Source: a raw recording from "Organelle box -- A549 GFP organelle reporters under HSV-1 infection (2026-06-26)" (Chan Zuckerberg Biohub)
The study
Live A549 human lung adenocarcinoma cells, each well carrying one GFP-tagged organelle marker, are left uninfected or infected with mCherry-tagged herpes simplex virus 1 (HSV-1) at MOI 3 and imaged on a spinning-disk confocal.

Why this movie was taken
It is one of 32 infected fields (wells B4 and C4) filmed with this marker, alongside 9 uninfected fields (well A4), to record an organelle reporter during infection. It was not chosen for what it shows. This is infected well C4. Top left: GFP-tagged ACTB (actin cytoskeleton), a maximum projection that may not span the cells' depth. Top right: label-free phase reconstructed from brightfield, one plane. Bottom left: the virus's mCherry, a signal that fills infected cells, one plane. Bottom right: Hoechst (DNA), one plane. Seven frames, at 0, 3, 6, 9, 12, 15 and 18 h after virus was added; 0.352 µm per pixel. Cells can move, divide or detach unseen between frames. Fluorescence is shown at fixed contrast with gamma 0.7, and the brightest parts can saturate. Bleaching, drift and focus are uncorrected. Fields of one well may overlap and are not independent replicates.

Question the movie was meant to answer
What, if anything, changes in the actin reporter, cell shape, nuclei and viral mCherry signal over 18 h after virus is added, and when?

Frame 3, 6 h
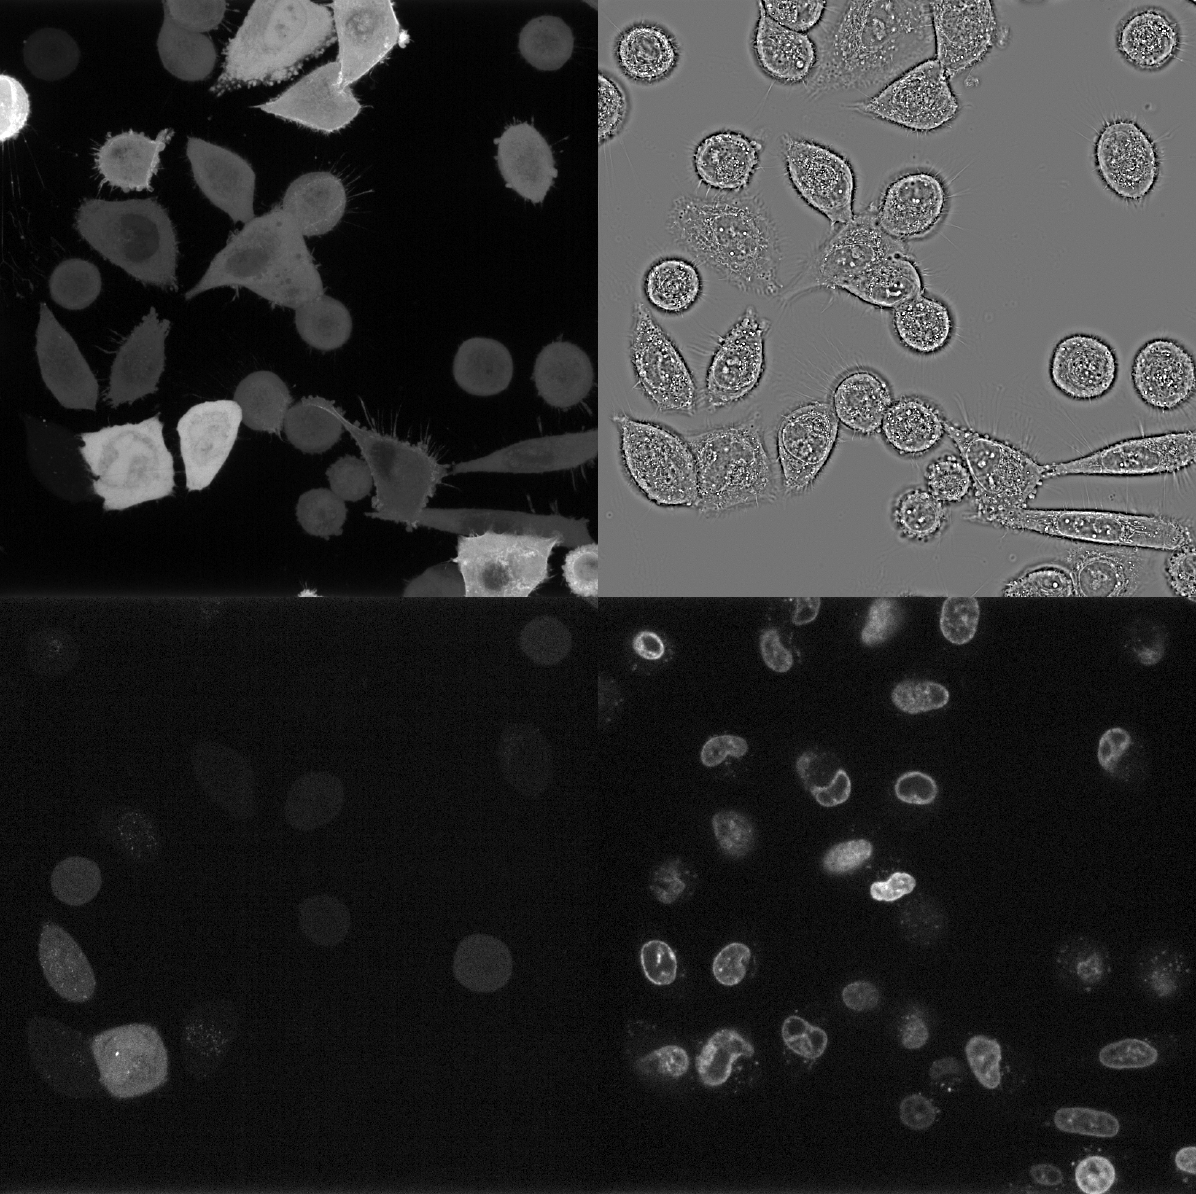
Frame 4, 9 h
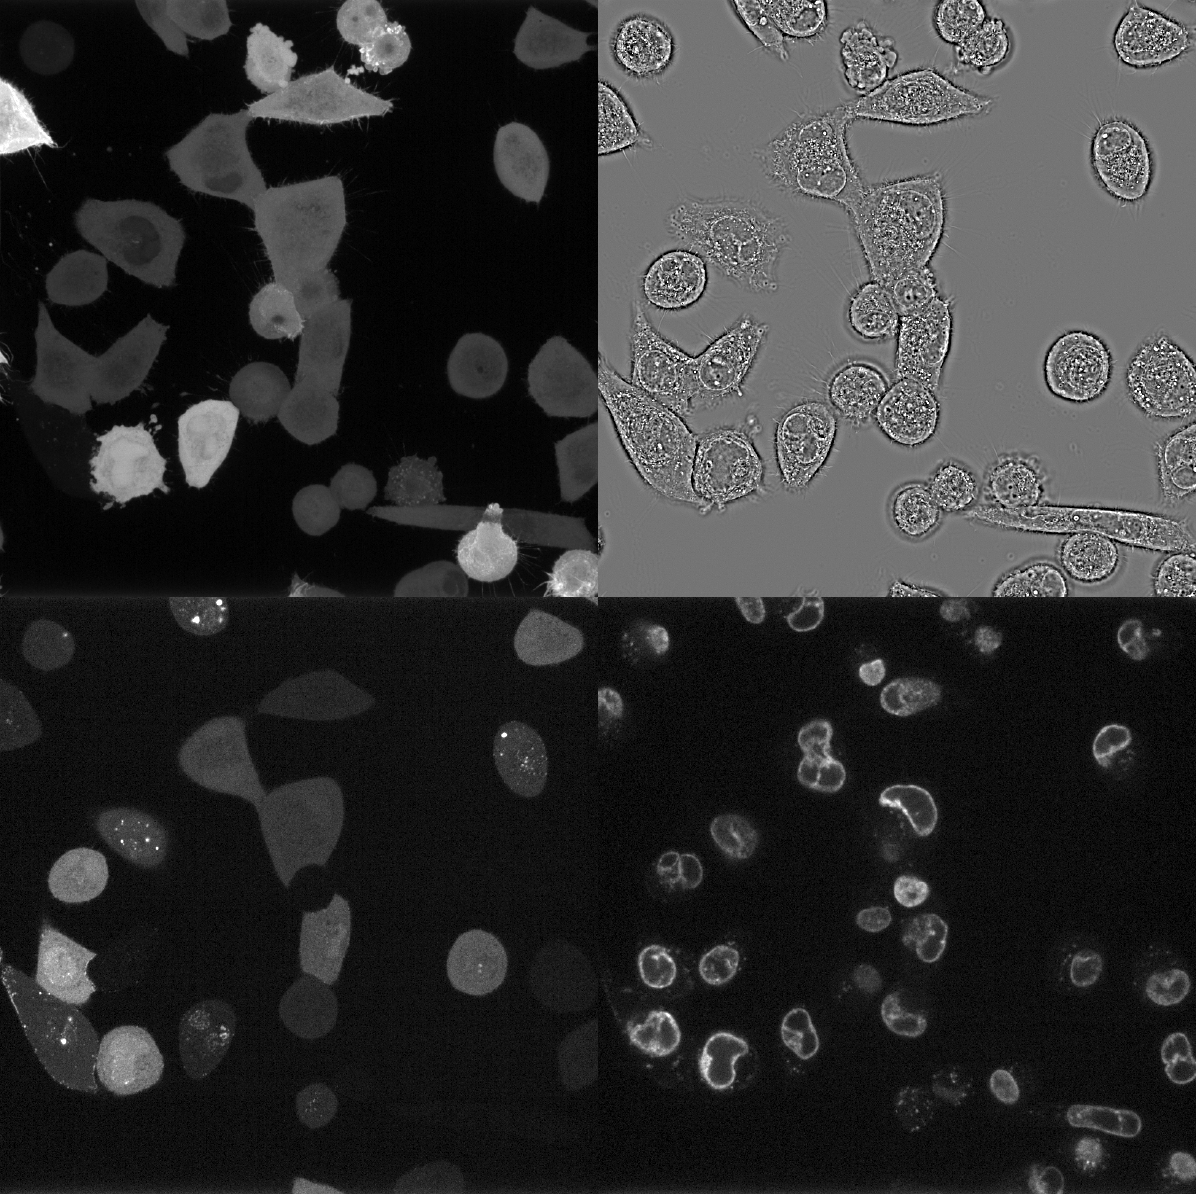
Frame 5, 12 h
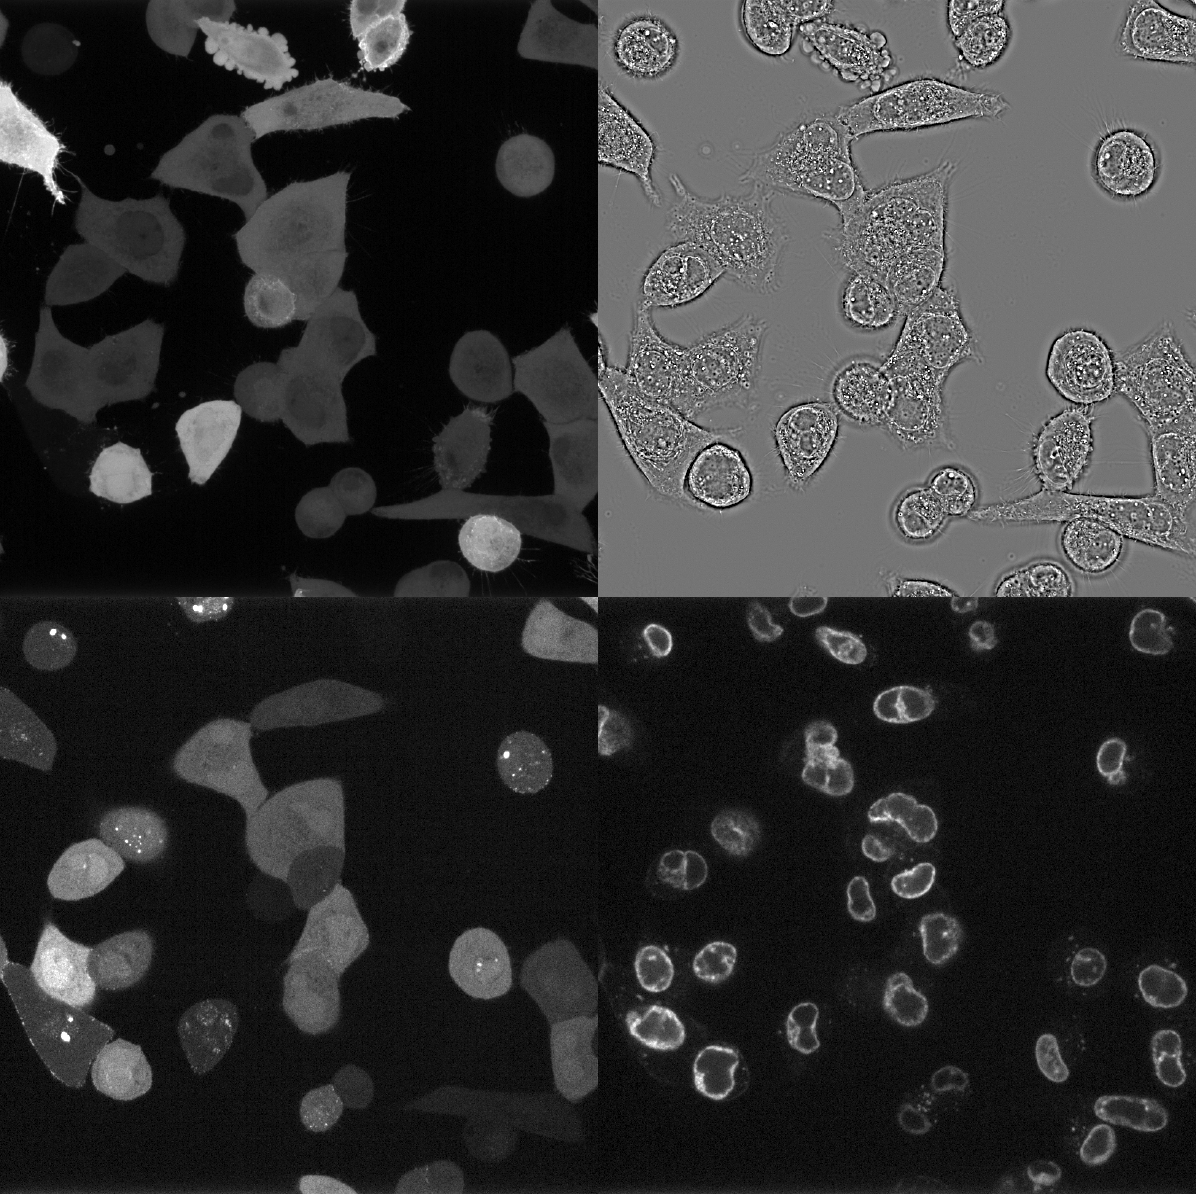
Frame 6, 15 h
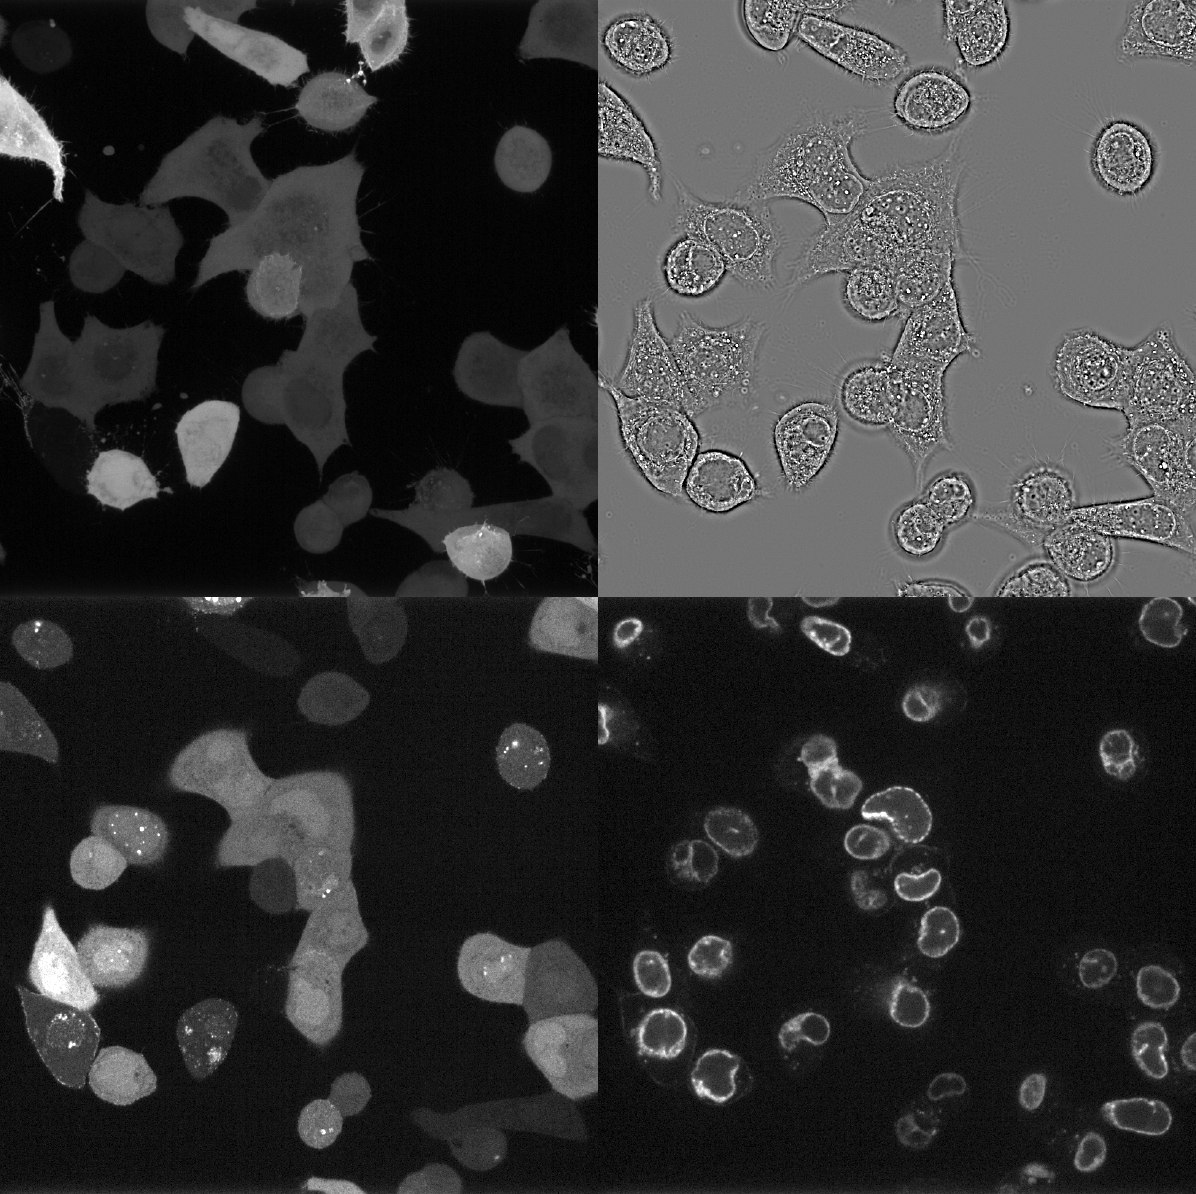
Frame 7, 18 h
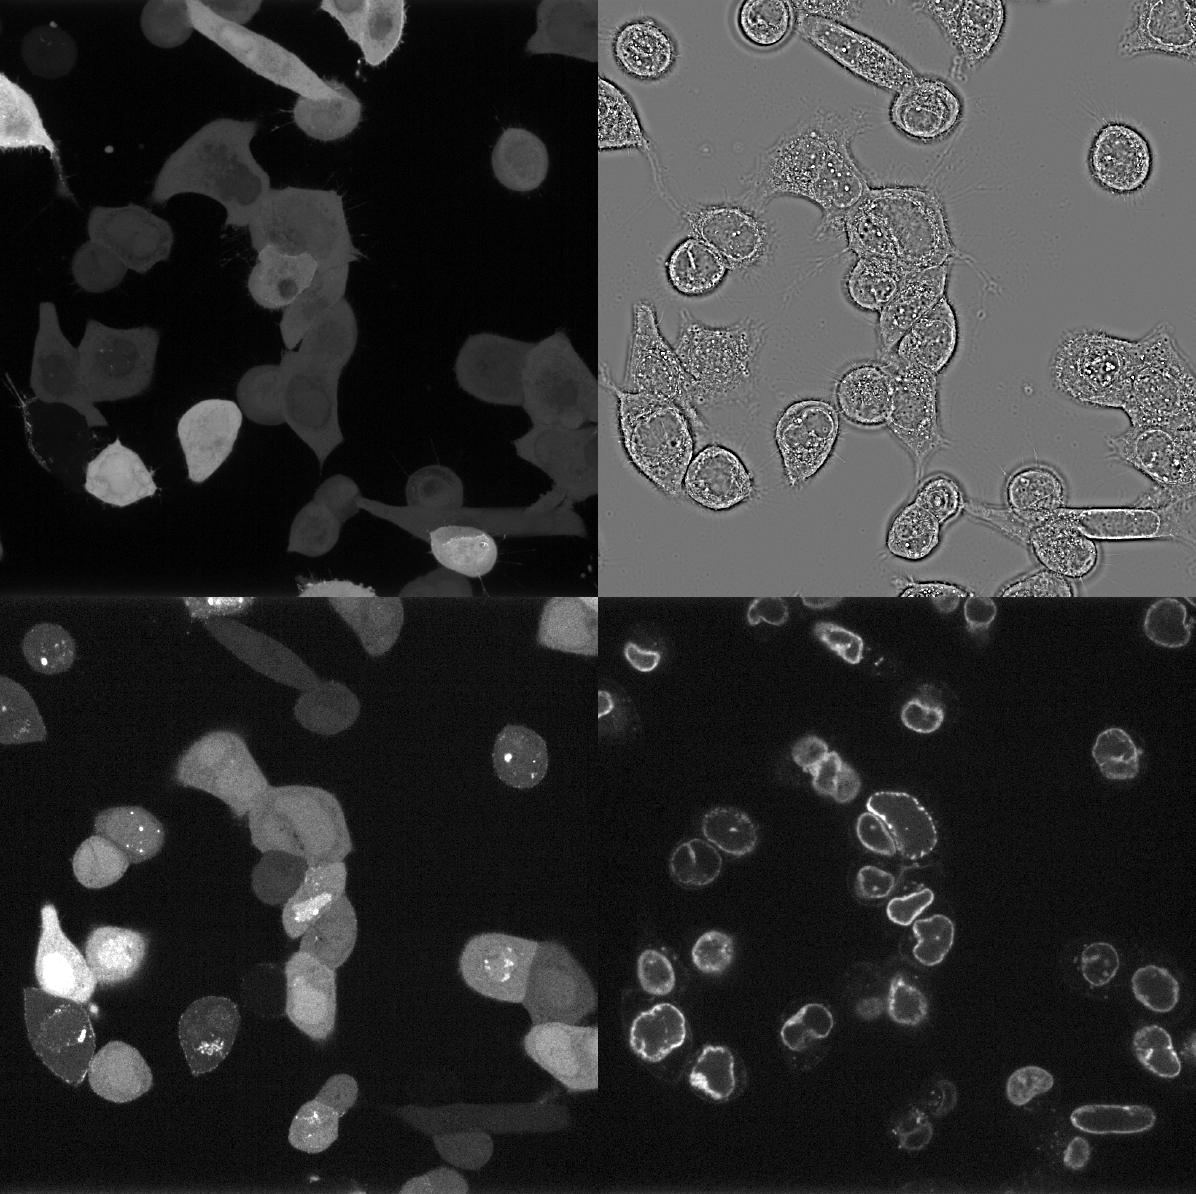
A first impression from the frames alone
Abrupt loss of nuclear exclusion of GFP-actin in a flat infected cell. Seen: the nucleus-to-cytoplasm GFP ratio rises from about 0.7 to about 1.1 between 12 and 15 h while the cell stays flat. The pair below keeps ratios near 0.7 despite stronger mCherry. Two flat cells in well B4 make similar jumps within one interval, and uninfected nuclei stay near 0.6. Known: HSV-1 remodels the nucleus, and actin normally shuttles with net export. Inference: a switch-like event, such as weakened nuclear barrier, altered actin export or import, or actin recruitment to the enlarged nucleus, which viral signal level does not predict. Rounding cannot easily explain it in flat cells, but the GFP panel is a maximum projection, so cytoplasm over the nucleus could contribute.

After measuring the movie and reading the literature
Three infected nuclei stop looking actin-poor
In three spread herpes-infected cells the nucleus, first darker than the cytoplasm for GFP-tagged actin, reached cytoplasmic brightness within one 3-hour gap; in two of them this is probably real entry, in the third a shape change may explain it.

The two tests this claim most needs, optical sections through the nucleus and a second reporter, could not be run: the GFP panel is a maximum projection and only actin is tagged. What follows is what the projection can say.

Uninfected A549 cells mostly keep GFP-actin partly out of the nucleus (median nucleus-to-cytoplasm ratio 0.48-0.65), although some bright cells sit near or above 1. The first reader reported that one flat infected cell loses this exclusion between 12 and 15 h. The ratio is right: 0.58, 0.60, 0.71, 1.06, 1.25 from 6 to 18 h. The flatness is not: its footprint shrinks 913->826->590 um2 and the mCherry plane cuts a growing share. It has no clear dark nuclear rim, and its intranuclear spots lose contrast. Projection of thickening cytoplasm could have produced it. The pair below stays at 0.71-0.76 late on, but rose to 0.82-0.87 while contracted at 6 h and then recovered, so shape alone moves this ratio.

Two adjacent cells in B4_11 are better evidence: 0.43->1.00 between 9 and 12 h and 0.54->1.08 between 12 and 15 h, nuclear signal rising about 75% and then holding. Footprints change 8-9%. Just after each jump a thin dark ring bounds the nucleus, and dark spots inside keep nearly their relative contrast. Overlying cytoplasm should have hidden both, so I infer real entry in these two. Against this, the ring fades in the right cell by 15-18 h, and summed GFP falls 19% and 8% in the jump intervals, so transfer from the cytoplasm is not demonstrated.

The search found these three jumps in 20 infected cell-intervals and none in 79 uninfected. Intervals repeat cells, and two of the three cells are neighbours, so no frequency or link to infection stage should be drawn. Some flat infected cells still exclude GFP-actin at 18 h by eye.

The cause is untested. A leakier boundary is my leading guess, because electron microscopy of HSV-1-infected cells shows dilated pores and impaired envelopes (PMC6584977, opened). Changed actin import, export or binding remains possible; nuclear actin changes are known in alphaherpesvirus infection (PMC3347030). Viral mCherry cannot decide, being a single plane.

The record has no paper. The searches returned no live single-cell account of such redistribution, though an older pore-gating study was not reachable. What is left as new is the live rise itself, in two clear cells and one doubtful one. The archive's 3D stacks would test projection; an inert or NLS reporter would separate leak from actin transport.

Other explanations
1. Maximum projection of cytoplasm over the nucleus as the cell thickens. It could have produced the target's jump: that cell retracted, has no clear ring and its spots lost contrast. About 45% for the target, 15% for B4_11, where ring, spots and footprint speak against it. The pair below proves that the effect exists here.
2. Real entry by blocked actin export, raised import or nuclear binding instead of a leak. Not excluded; continued N/C rise to 1.2 favours it somewhat, smooth nucleoplasm without filaments and the nuclear plateau favour equalisation. About 40% given real entry.
3. Cytoplasmic loss alone (shutoff, bleaching, thinning). It contributes to the ratio, since summed GFP falls, but cannot raise nuclear GFP. About 3% as sole cause.
4. Division-related envelope breakdown: nuclear outline and shape persist. About 2%.
5. A dying cell becoming permeable in general: B4_11 cytoplasm becomes mottled and both cells retract by 18 h, yet GFP and mCherry remain inside. Not excluded as the cause of a leak, about 10% given real entry.

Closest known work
Nearest: PMC6584977 (Wild 2019; opened, passages read). EM and cryo-FESEM of HSV-1-infected Vero cells show dilated nuclear pores and envelope impairment, facilitated by Us3. Same: HSV-1 damages the nuclear boundary. Differs: fixed cells, no soluble-protein redistribution, no timing in single live cells, no actin. Left as new: a live GFP-actin rise in the nucleus, in three cells.
PMC3347030 (review; opened, passages read): alphaherpesvirus nuclear actin filaments, enlarged nuclei, lamina disruption. Differs: filaments, not a smooth GFP-actin rise.
PMC13757682 (2026 review; opened, keyword passages): the passages returned mention no loss of the barrier.
PMC3814595 (review; opened, passages): passive limit about 20-40 kDa; says viruses including herpesviruses disrupt transport.
PMC7175109 (torsin review; opened, one passage): envelope integrity in general.
PMC4999551 (HCMV nuclear F-actin) and PMC13761373 (nuclear rupture followed with NLS-GFP): not opened, abstract openings only.
Hofemeister and O'Hare on pore gating in HSV-infected cells is a lead from memory; a check did not return it, so it is untested and could bear directly on this.

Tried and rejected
Automated N/C over all nuclei: unreliable in rounded or overlapping cells (ratios up to 22), so only tracked cells with cytoplasm around the nucleus were used.
First target segmentation merged with a neighbour at 15-18 h; replaced by seeded hulls.
Watershed footprints failed from 12 h (its circular nuclear cores are unaffected and were used for the dark spots). Component footprints merged cells. Replaced by hand-set dividing lines, which carry some error.
Viral mCherry N/C as a test of general barrier loss: uninformative, since the single plane passes above thin cytoplasm.
Nuclear swelling at the jump: areas rise 225->277, 363->423, 362->459 um2, then plateau, but they were rising earlier in B4_11 and focus may contribute.
N/C near 1 also occurs in bright uninfected cells from 0 h, so a high ratio alone is not evidence.
Successive jumps in neighbouring cells as evidence of an infection stage: dropped, two cells are too few.

